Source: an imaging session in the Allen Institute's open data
# Fidgets during a film bring a selective surge of input to mouse visual cortex

The mouse in this session never ran. For eleven and a half minutes it sat in front of a screen, and its running disc turned about 53 degrees in all. But six times during a film it shifted its body for a few seconds, and each time the excitatory input to dendrites in its primary visual cortex surged. Showing the film raised the rate of large glutamate transients by about a tenth. A fidget during the film raised it by about half.

The surge was selective. A little over half of the inputs joined it, in a repeatable order, and the most faithful visual input in the recording did not join at all. Taken together, the inputs answered the film no more strongly than at rest. The biggest fidget of the session, which happened on a blank grey screen, produced no surge. These observations come from one mouse and seven long movements, so they are well-measured cases and not yet general rules.

## The system and the experiment

A neuron in the upper layers of visual cortex receives thousands of excitatory synapses. They come from nearby cells, from layer 4, from the thalamus and from other cortical areas. Each releases the transmitter glutamate when its own axon fires, though not on every spike. Recording a neuron's spikes shows the outcome of all this input. Recording glutamate along its dendrites shows the separate contributions before they are added up.

Here the dendrites carried iGluSnFR4f, a fast fluorescent glutamate sensor that can detect the release of single vesicles in the living brain (Aggarwal and colleagues, Nature Methods, 2025). A SLAP2 two-photon microscope scanned chosen strips of tissue roughly 90 to 250 times a second in a four-month-old wild-type male. It covered eleven stretches of dendrite, three at 100 µm below the surface and eight at 143 µm, near the top of layer 2/3. The type and number of the parent neurons are unknown. A red voltage sensor was also imaged, but the available traces showed no identifiable spikes, so this account concerns input alone.

The dendrites held 213 sites of glutamate release. A site approximates a synapse, although close neighbours can share a signal; 82 remain if sites must lie at least 2.5 µm apart. The median site produced a large transient about every three seconds, and a transient lasted about 25 ms at half height. Smaller releases go uncounted. The average brightness of a site, called its glutamate signal below, includes them.

The mouse had no task. It saw 30 seconds of grey, a five-minute film of "zebra noise" (shifting black and white stripes) twice in a row, and a minute of grey. Imaging continued for about two minutes afterwards. Whatever a synapse repeats, beyond chance, at the same moment in both showings can be credited to the film. The clocks agreed well: the synapses repeated themselves best at a delay of 300.00 seconds, the length of the film.

## Small movements raise input, and the rise outlasts them

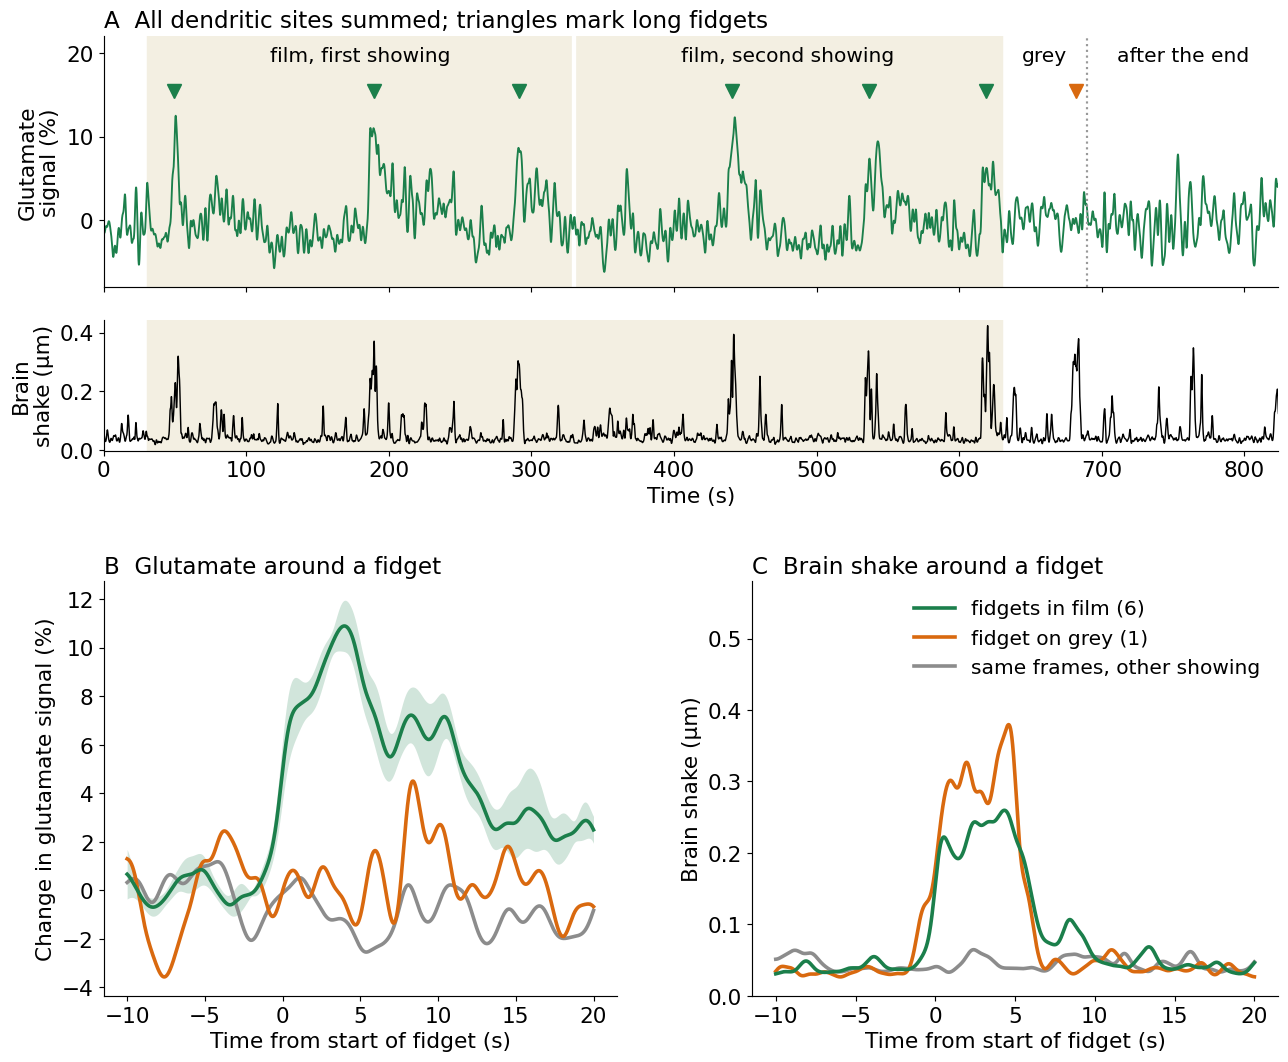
No video was available, but fidgets showed up both on the disc and as a slight shaking of the brain, a fraction of a micrometre in size. Six during the film lasted between five and nine seconds (panel A). In their first five seconds the glutamate signal summed over all sites rose by 9.3%, and the rate of large transients climbed from 0.30 to 0.47 per site per second. That is 55% above the preceding seconds, or 40% above the average for quiet viewing. The count rises when transients grow larger as well as more frequent; allowing for the brighter signal leaves a rise of 10 to 30%. When the same frames played in the other showing, with the mouse at rest, the signal did not rise (panel B).

The six surges were much alike, between 8 and 12%, although the disc turned by less than one degree in some and eleven degrees in another. Sixteen brief twitches, all under two and a half seconds and mostly too slight to turn the disc, changed the signal by only 0.3% over the same window. The surge also outlived the movement. Ten to fifteen seconds after a fidget began, the brain was nearly still again, yet the signal remained 4.4% high. It took about a minute, dotted with twitches, to subside.

Of the 213 sites, 120 (56%) rose significantly and 8 fell. The rising sites gained a median of 15%. Largely the same sites responded each time: the pattern across sites in the first three fidgets correlated at 0.68 with that in the last three.

A response that varies little with the size of a fidget and lingers after it looks like a change of brain state. Other work shows that noradrenaline axons in cortex are active during rapid pupil dilations, and that acetylcholine axons stay active through longer arousals such as locomotion (Reimer and colleagues, Nature Communications, 2016). A long fidget probably marks such an arousal, which makes many of the presynaptic neurons fire more. Neither the pupil nor these transmitters could be examined here, so this is an inference.

## On a grey screen, the biggest fidget produced no surge

Near the end of the final grey minute the mouse moved for six seconds and turned the disc 13 degrees, further than in any fidget during the film. The brain also shook harder than in the average film fidget (panel C above). The summed glutamate signal changed by 0.0%, and the transient rate slipped from 0.31 to 0.26 per second. The sites that normally joined the surge gained 3%, against 14 to 21% in the six film fidgets.

This argues against the dullest explanation, that shaking merely moved bright dendrites into focus. Other observations agree. The focus shifted in different directions in different fidgets while glutamate always rose. Bright red structures in the same field changed by about 1% or less on average. The dim red signal on the dendrites themselves did rise, by 5%, but green light leaking into the red detector can account for most of that.

The tempting reading is that the surge needs visual drive, and has little to build on when the screen is blank. Published work supports this only in part. Running raises the activity of excitatory neurons in visual cortex during visual stimulation and barely does so in darkness, but in that study a grey screen worked almost as well as gratings (Pakan and colleagues, eLife, 2016).

The mouse may instead have been aroused already. This fidget came only a minute after the previous one, against 80 to 150 seconds between the others, and the surge sites were still about 3% above their usual starting level. Or the movement may have been of another kind, such as a postural adjustment without arousal. One long fidget cannot decide between these.

## Inputs join the surge in order

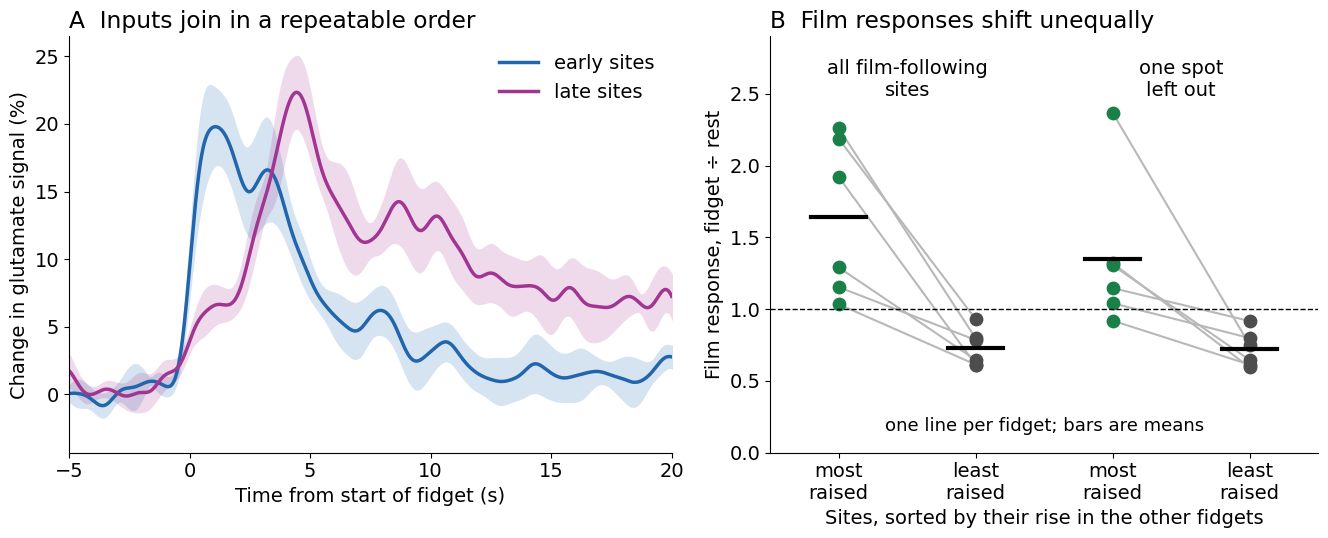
The rising sites did not rise together (panel A; shading is the standard error across fidgets). Their order in five fidgets predicted their order in the sixth. The earliest quarter jumped by about 20% within the first two seconds, and their rate of large transients roughly tripled, from 0.24 to 0.84 per second. They then faded, to under 4% at ten to twenty seconds.

The latest quarter had gained only 6% in the first two seconds. They peaked between four and five seconds, while the mouse was still moving, and were still 8% high at ten to twenty seconds. The early sites led in all six fidgets. These groups are the two ends of a spread, and need not be separate classes.

During the film, the dendrites therefore receive a prompt rise in input as a fidget begins, followed by a slower one that persists. A plausible guess is that the early axons carry an alerting signal, while the late ones belong to neurons whose excitability builds under neuromodulation. The early sites are unlikely to report movement as such, since they gained only 3% in the fidget on grey. The late sites might instead follow a later phase of the movement.

## More glutamate does not mean a stronger picture

The two showings separate extra glutamate from a stronger response to the picture, because the quiet showing predicts the moment-to-moment response that each site should give to the frames that played during a fidget.

Taken together, the sites that followed the film responded to it about as strongly during fidgets as at rest, at 1.04 times their resting strength. That steady total hid a difference between inputs (panel B above). The half of these sites most raised by the other five fidgets answered the film 1.6 times as strongly as at rest, with a range of 1.0 to 2.3. The other half answered it at 0.73 times their resting strength, with a range of 0.6 to 0.9. The first half came out ahead in all six fidgets, and the gap had mostly closed ten to twenty seconds later.

The gap is firmer than the strengthening. Much of the strengthening came from one spot on a shallow branch, four sites so close that they may be a single synapse, whose film response roughly tripled. Without that spot the factor was about 1.35. Predicting each site from its own quiet showing alone, instead of from all the sites, gave 1.2 with the spot and 1.0 without it. The weakening stayed between 0.7 and 0.8 throughout, but it has an ordinary rival: if the eyes moved during a fidget, the film would land differently on the retina and match the other showing less well.

For some seconds, then, the balance of film input tilts towards the sites that join the surge, with at least one strongly amplified. The likeliest mechanism lies upstream, with arousal raising the gain of some presynaptic neurons and leaving others unchanged or inhibited. A change in release probability at the terminals would look the same here.

## Most synapses follow the film faintly, and do not tire of it

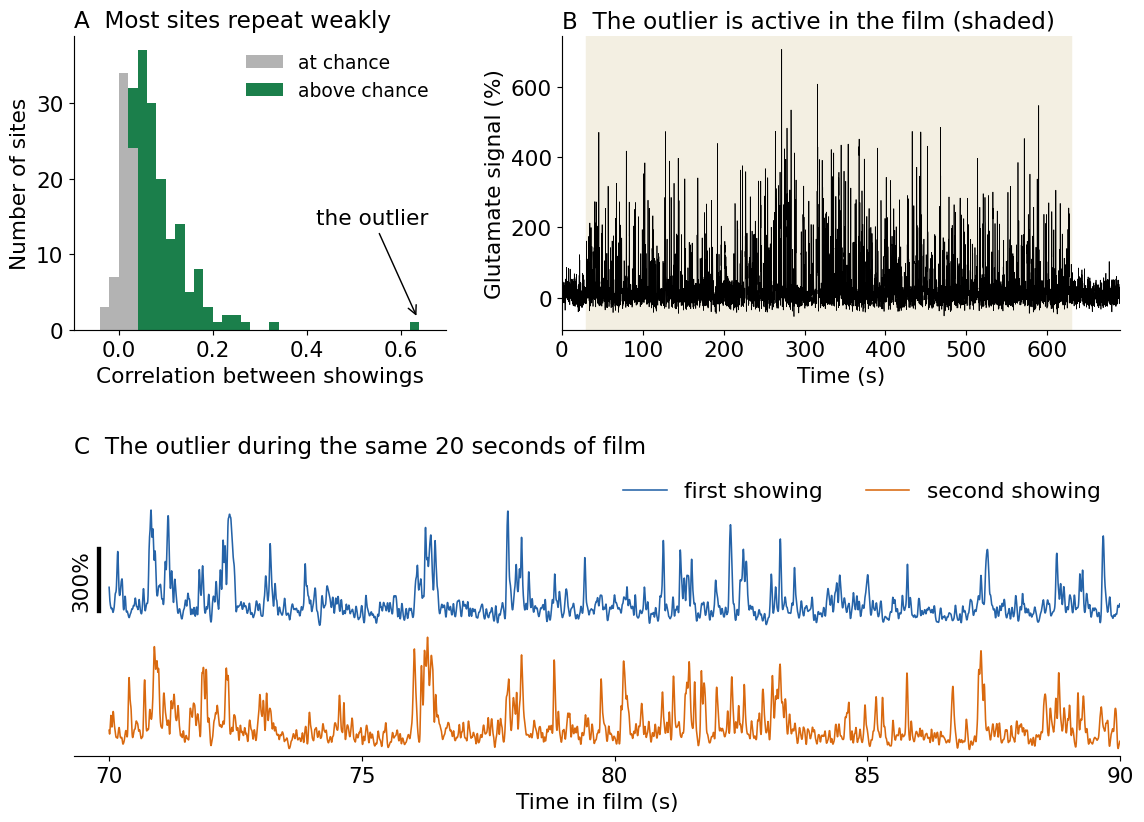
At 145 of the 213 sites (68%), the rapid fluctuations in the two showings resembled each other more than they did when shifted in time. The resemblance was slight. The median correlation between showings, at a resolution of a tenth of a second, was 0.056, and only eight sites exceeded 0.2 (panel A). Photon noise lowers these figures, so they understate the reliability of the synapses themselves. Discounting brain motion, or the signal common to all sites, left the count almost unchanged. The shallower dendrites followed the film more often, at 86% of sites against 60%, but three branches are too few to credit this to depth.

The film mostly changed when and where glutamate was released. With the mouse at rest, the transient rate was 0.30 per site per second on grey and 0.33 during the film, and the average glutamate signal was no higher. A minority of inputs changed much more: 32 sites at least doubled their rate, where chance would give about seven. Film responses matched across showings within a window about 200 ms wide. No site locked to the 30 frames per second of the film, and no dependable order of leading and lagging sites emerged.

The response to the start of the film was brief. When the film first replaced grey, the summed signal rose by 15% between 150 and 400 ms, and was within 2% of baseline after a second. The same opening frames gave only 6%, little more than an ordinary fluctuation, when they followed directly on the end of the first showing. Each of these is a single event. Over minutes the inputs held steady: on frames that the mouse watched quietly both times, the second showing drew 99.5% as many transients as the first (95% interval, 96 to 103%). Rapid inhibition and synaptic depression probably trim the opening burst, after which the ever-changing pattern keeps recruiting different inputs.

Much of what the dendrites shared did not come from the film. Summed input at the two depths rose and fell together, with a correlation of 0.43 during the film and 0.46 on grey. Comparing one depth in one showing with the other depth in the other gave only 0.14. About a third of the shared fluctuation was therefore locked to the film. The rest probably reflects the ongoing activity of the local network.

## One synapse is almost purely visual

One site at 143 µm stood far outside this crowd (panels B and C above). Its two showings correlated at 0.64, nearly twice the value of the next best site. It produced 752 large transients during ten minutes of film and no more than 10 during ninety seconds of grey, at least an elevenfold difference in rate. It fell nearly silent as soon as the film stopped.

This synapse released in short volleys at particular moments of the film. Of its transients, 42% had a partner within 50 ms in the other showing, against 13% by chance. It did not tire, giving 367 transients in the first showing and 385 in the second. Fidgets did not recruit it; its signal fell by 4%, which is within chance, and it followed the film as faithfully as at rest.

It was also the cleanest signal in the recording, which must account for part of its lead. But signal quality did not predict repeatability across the other sites. Nor was it light leaking from the screen, since its nearest neighbour, 3 µm away, was uncorrelated with it.

A reasonable guess is that this terminal releases with high probability and belongs to a strongly driven, selective cortical neuron, perhaps in layer 4. Its near silence on grey fits a thalamic axon less well, since thalamic relay cells usually keep firing without a pattern. The wider point is that inputs on one branch can differ widely in how dependably they report the scene. Whether this synapse also has a large electrical effect is unknown.

## Neighbours on a branch carry different messages

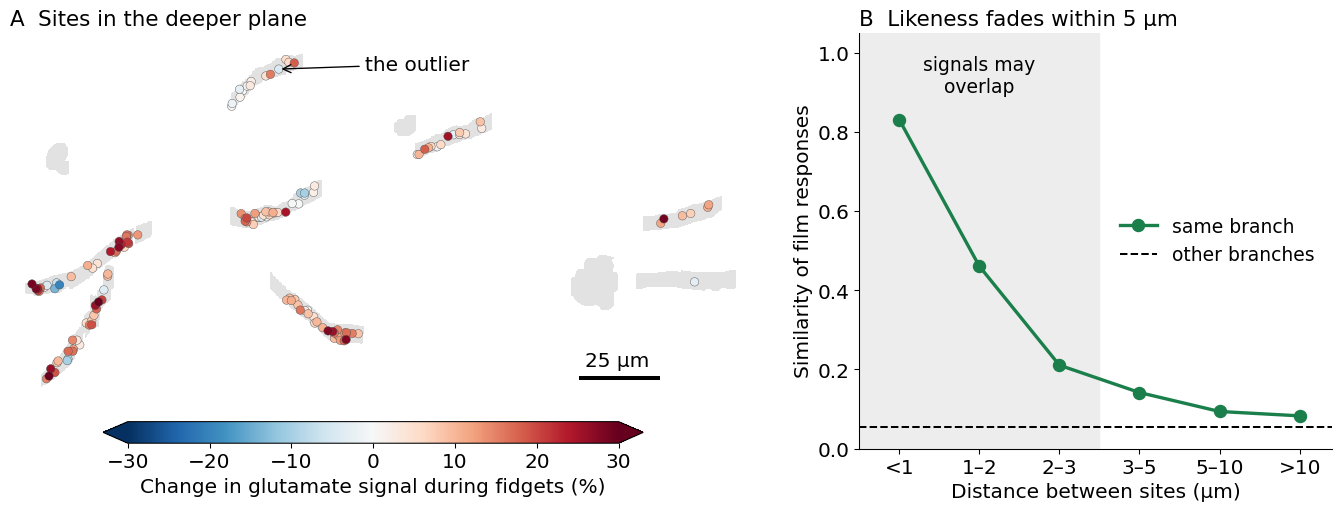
Dendrites can amplify inputs that arrive together at nearby synapses, so it matters whether similar inputs sit side by side. In mouse visual cortex, nearby synapses are reported to have overlapping receptive fields, an arrangement that local plasticity rules can produce in models (Kirchner and Gjorgjieva, Nature Communications, 2021).

Here the likeness between neighbours was short-ranged (panel B). On a scale where 1 means identical film responses after allowing for noise, sites less than 1 µm apart scored 0.83. Many of those pairs are probably one synapse seen twice, or glutamate spreading from one terminal. Similarity fell to 0.21 at 2 to 3 µm and 0.14 at 3 to 5 µm, which was not clearly above random pairs on the same branch. Beyond 5 µm it was 0.09, compared with 0.05 for sites on different branches.

Sensitivity to fidgets was just as finely mixed (panel A). Beyond 3 µm, one site's surge said nothing about that of another on the same branch, with a correlation of −0.01. The outlier illustrates the scatter in film responses. Two of the sites most like it, with similarities of about 0.55, lay on other branches 46 and 62 µm away, while its film-following neighbours within 6 µm scored 0.15 or less.

A few separated sites were coupled. Two spots 8 µm apart on one shallow branch released within 30 ms of each other three times as often as chance, though this involved under a tenth of their transients. One axon touching the branch twice could explain this, but so could shared drive, and a pair on different branches 78 µm apart was at least as tightly coupled.

These branches seem to sample many different axons, with any strong clustering confined to a few micrometres, where this recording can barely tell synapses apart. If so, arousal does not switch whole branches on or off. It changes the balance among intermingled inputs, so that a single stretch of dendrite can receive both a steady report of the scene and one that depends on what the animal has just done.

